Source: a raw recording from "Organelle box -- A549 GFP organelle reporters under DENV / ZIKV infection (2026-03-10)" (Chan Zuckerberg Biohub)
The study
Live human A549 lung adenocarcinoma cells, each well carrying one GFP-tagged organelle marker, were imaged in 3D every 6 h on a spinning-disk confocal. There were four conditions: two uninfected replicate wells, Dengue virus and Zika virus. Filming began a few hours after virus was added to the infected wells; the dose is not given.

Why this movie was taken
It is one field from an uninfected control well (B4), a comparison for infected wells with the same marker. The collection covers many fields and several organelle markers; this field was not chosen for any event. Left panel: GFP-tagged SLC3A2, a plasma membrane marker, as a maximum projection that may not span the cells' whole depth, shown with gamma 0.7; the brightest parts can saturate. Right panel: label-free phase of the same field, one plane, reconstructed from brightfield. There is no nuclear marker. Scale 0.353 µm per pixel. Only 4 frames, at 0, 6, 12 and 18 h after the first, so cells can move, divide or detach unseen between frames. Bleaching, drift and focus are not corrected.

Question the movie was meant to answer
Without virus, how do the number, shape and arrangement of the cells and the distribution and brightness of the SLC3A2 signal compare across 18 h, and does anything change?

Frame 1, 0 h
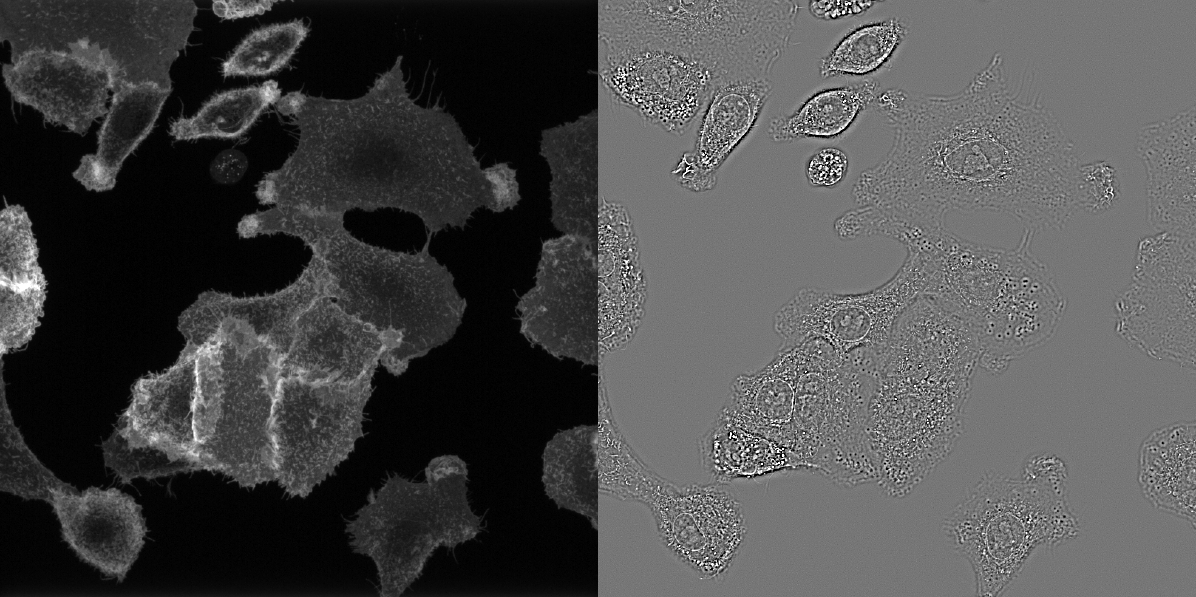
These A549 cells, derived from a lung adenocarcinoma, grow as adherent epithelial-like cells that crawl, divide and form loose islands. The tagged protein, SLC3A2 (CD98 heavy chain), is a single-pass membrane glycoprotein known to carry amino acid transporters such as LAT1 to the surface and to associate with β1 integrins. This uninfected well asks how much the cells and their surface change over 18 h without virus.

The culture is subconfluent: an island of several contacting cells sits among broad, flat cells and a few compact, spindle-shaped ones, with much bare substrate left. SLC3A2 marks the whole surface, including short microvillus-like projections on top and fine filopodia or retraction fibres at the edges. It is brightest along cell contacts, where two membranes meet, stand upright or overlap, so the projection adds their signal; this need not mean recruitment to junctions. Stacked membrane probably also brightens the compact cells and the knob-like ends of several cells, which look like ruffled or retracting protrusions. Thinly spread cells are dimmer, though expression may also differ.

Phase shows intact nuclei in many cells and clustered vesicles or droplets in one island cell. The small, round, weakly labelled body near the spindle cells is probably a dying cell or fragment.

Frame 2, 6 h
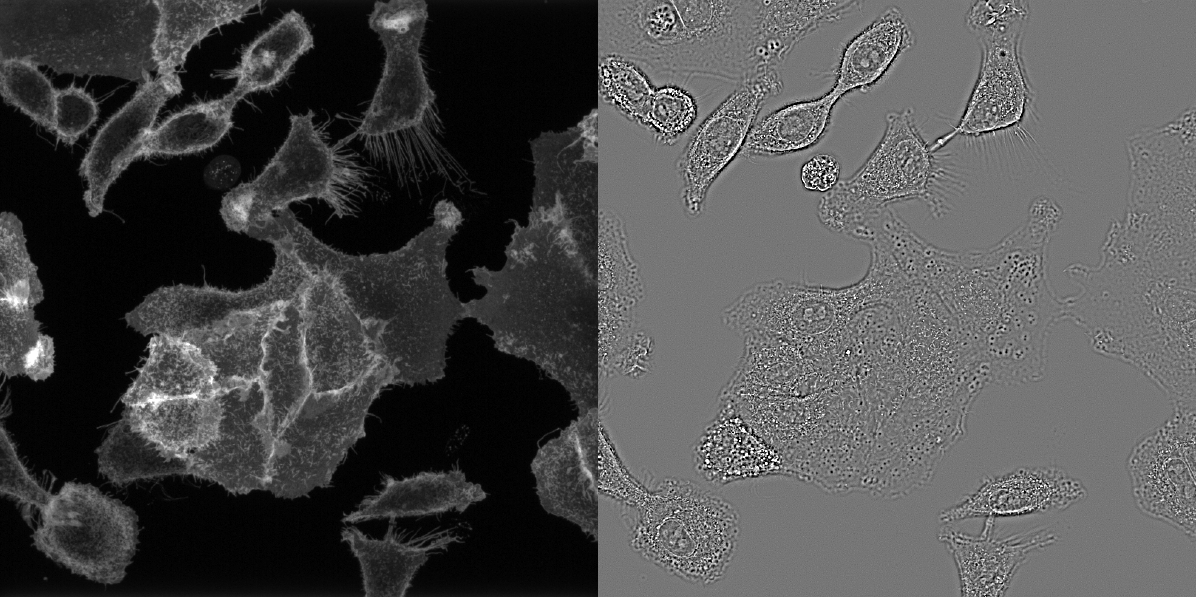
The uninfected cells are probably proliferating as well as moving, and they now cover about 48% of the field, up from 43%. The large flat cell above the island has given way to two smaller cells, joined in phase by a thin strand. Long, mostly parallel SLC3A2-positive fibres extend from them into substrate it had covered. This fits an unseen division: in other epithelial cells, rounding mothers stay tethered by retraction fibres, along which daughters respread (PMC7614879). Retraction plus an incoming neighbour is less likely. The spread cell below the island is likewise replaced by two cells linked by a strand, and a granular cell at the upper left by a rounded pair, perhaps a third division. The two spindle cells are different: both were already present and are now joined by a process.

The island stays together but is divided by more borders than before, so its cells have rearranged and some may have divided. The bright border at its left, which ran lengthwise between two nuclei, now runs crosswise between two microvillus-rich cells; a turning pair or a division could explain this. The flat neighbour to the right has spread to touch the island.

SLC3A2 remains mainly at the surface, with a brighter patch near the nucleus of the upper spindle cell, as at 0 h. Its average brightness over cell-covered area is within about 10% of the first frame.

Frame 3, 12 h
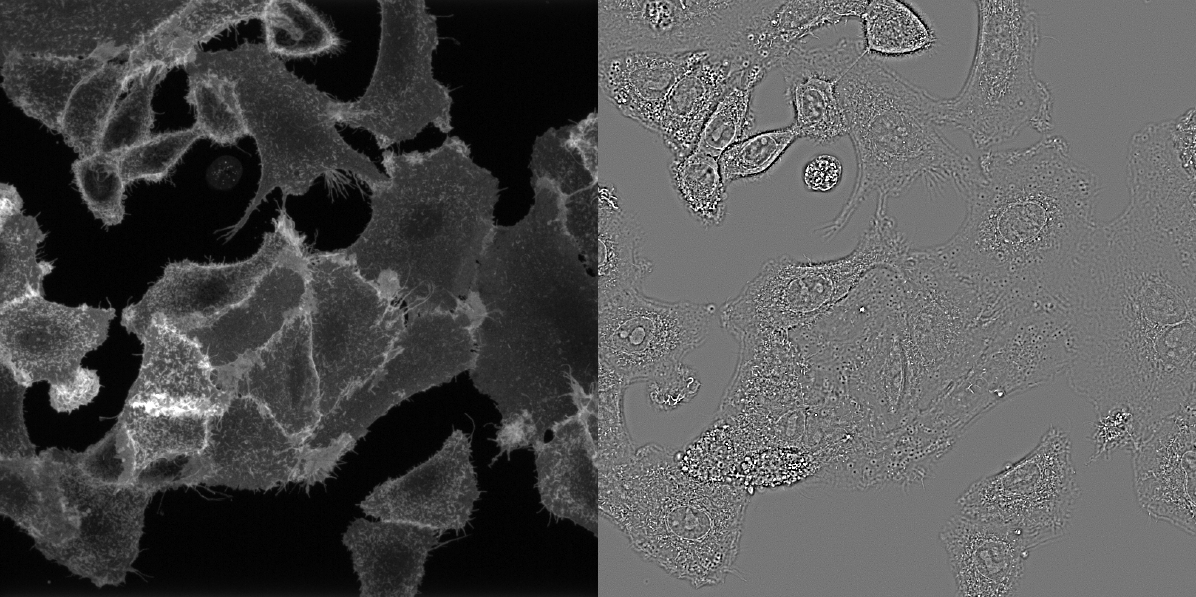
The culture is becoming more continuous, mainly because cells are spreading and joining neighbours; they now cover about 63% of the field, up from 48%. The two presumed daughters above the island have flattened, and most of their long fibres are gone, probably retracted or overrun as the cells re-adhered. The pair below the island has also broadened, and its strand has given way to a direct border. Such respreading supports the earlier division reading without proving it. The compact group at the upper left is tighter and has grown from about five cells to six, by division or immigration.

A broad cell with a clear nucleus now fills much of the gap between these upper cells, the island and the flat right-hand neighbour. It may have crawled in or come from division of the island's flat edge cell. That neighbour now has a long border with this cell and the island, and another cell touches the island's lower left.

SLC3A2 still outlines the cells, dimmer where they are thin. The crosswise border between the island's two microvillus-rich cells has become a broad, very bright band, probably overlapping or folded membrane; a smooth area nearby has few surface projections, perhaps a newly spread cell or lamella. The granular, weakly labelled cell below now shows as two patches on either side of the lower bright cell, which has either spread over it or come between two daughters. The small round body remains inert.

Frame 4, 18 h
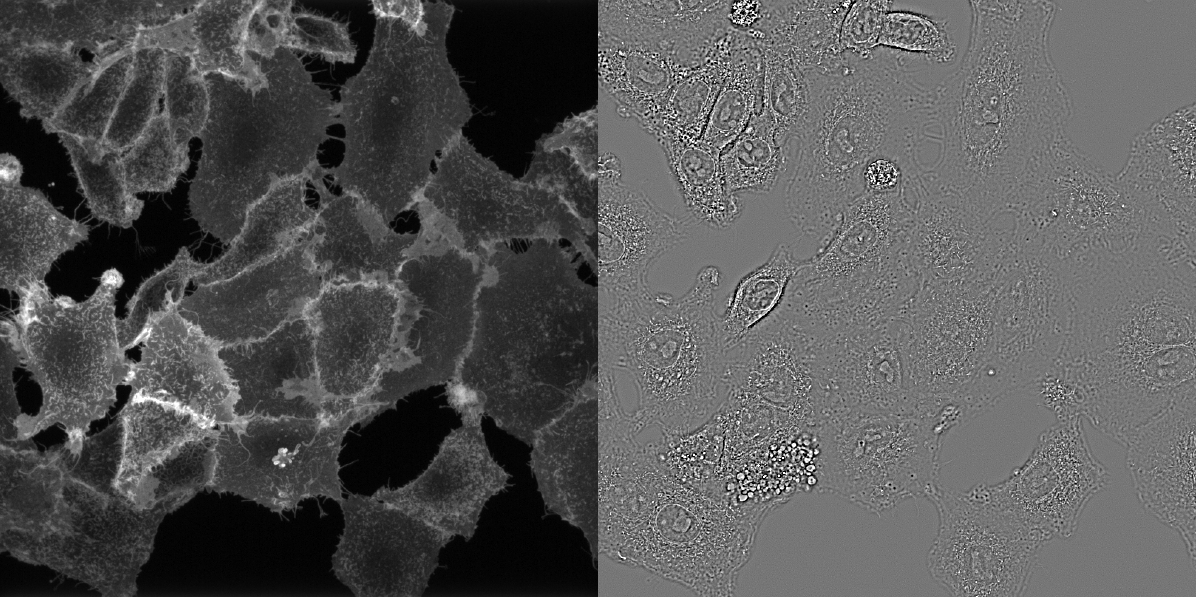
The cells now form a mostly connected layer, through continued spreading and probably another division; they cover about three-quarters of the field, up from 63%, and bare gaps remain. The two presumed daughters above the island have flattened into broad cells, closing most of the gap and meeting its upper edge, while cells on the left now touch the island too. Holes crossed by fine SLC3A2-positive bridges mark contacts that are still incomplete.

The elongated cell on the island's upper left edge, which had one visible nucleus, has been replaced by two narrower cells in line, each with a nucleus and joined by a thin neck. This fits an unseen division, though an incoming neighbour is possible.

The bright band persists, narrower, at the border between the two microvillus-rich island cells, supporting overlapping or upright membrane. Beside it, the vesicle cluster now shows larger, distinct refractile bodies, some over 2 µm across. SLC3A2 is weak over them overall but forms many fine rings there, roughly 1.5–2 µm wide. The rings could be membrane around vacuoles, or the cell surface moulded over vacuoles or lipid droplets. Since this well is uninfected, such bodies alone would not indicate virus.

A very bright SLC3A2 cluster has appeared over a lower island cell. The small round body has shifted by about 19 µm onto the cell layer, as a loose dead cell could. SLC3A2 elsewhere remains mainly at the surface, with average brightness over cell-covered area nearly unchanged since 6 h.

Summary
Uninfected A549 cells crawl, spread and probably divide, while SLC3A2, which carries amino acid transporters and associates with β1 integrins, marks their surface. At 0 h, a contacting island sat among isolated cells and bare substrate, with about 43% of the field covered. By 6 h, the flat cell above it and the spread cell below had each given way to two smaller cells joined by a thin strand. Parallel membrane fibres beside the upper pair fit unseen division, in which a mother rounds up but stays tethered to the substrate. The island also gained internal borders. By 12 h, the presumed daughters had flattened and most fibres were gone, a broad cell filled much of the gap beside them, and the island joined its flat right-hand neighbour. By 18 h, a broad, connected layer covered about 75% of the field but still had gaps. Contacts rearranged throughout, but compact cells at the upper left stayed clustered. SLC3A2 remained mainly at the surface, strongest where membranes met or stacked and dimmer in thinly spread cells, with a few bright patches near nuclei. The small round body never spread, consistent with a dead cell or fragment.

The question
The movie answers partly. Cell number appears to rise, with the best evidence for division between 0 and 6 h, but overlap, cells crossing the field edge and 6 h gaps prevent an exact count or lineage. Shape and arrangement clearly change: covered area rises through 43, 48, 63 and 75% as separate cells and an island become a mostly connected layer. SLC3A2 distribution follows these changes, gaining new cell borders while remaining mainly at the surface. Its average brightness over covered area rises by about 8% from 0 to 6 h and then stays level, so the field's total signal grows roughly with the area covered. These are approximate values from a projection with gamma reversed, some saturation and no correction for bleaching or focus. Three other uninfected fields, two from the second control well, also gain coverage while average brightness stays within about 10% of its start. Infected wells should therefore be compared at matched times and densities; this few control fields cannot define variation between wells.

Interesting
1. At 18 h, an irregular, very bright SLC3A2 cluster about 7 µm across, with a short tail, lies over a lower island cell, near its nucleus in phase. It could be internalised membrane, since CD98 is known to be endocytosed and recycled in liver cancer cells (PMC4594993), or a fragment from another cell lying on top. Confidence in either is low. Bright clusters also occur over cells in other uninfected fields, so one alone would not indicate virus. The original z-stack, with an endosome or lysosome marker, would separate them.

2. The large flat cell on the right seems to contain two closely pressed nuclei at 12 and 18 h, with no SLC3A2 border between them. Failed cytokinesis or fusion could explain this; confidence is moderate to low, since overlapping cells are possible. A DNA dye and imaging every few minutes would test it.

3. The compact, granular cell at the island's lower left has weak SLC3A2. By 12 h it shows as two patches on either side of a brighter cell, and by 18 h the inner patch holds large refractile bodies with fine SLC3A2 rings over them. Vacuoles bounded by SLC3A2-bearing membrane, or surface membrane moulded over vacuoles or lipid droplets, are possible, as is early degeneration. The change is fairly clear, though focus may contribute, and individual rings could not be matched to individual bodies; its cause is unknown. The z-stack, with lipid-droplet, lysosome and viability dyes, would help.

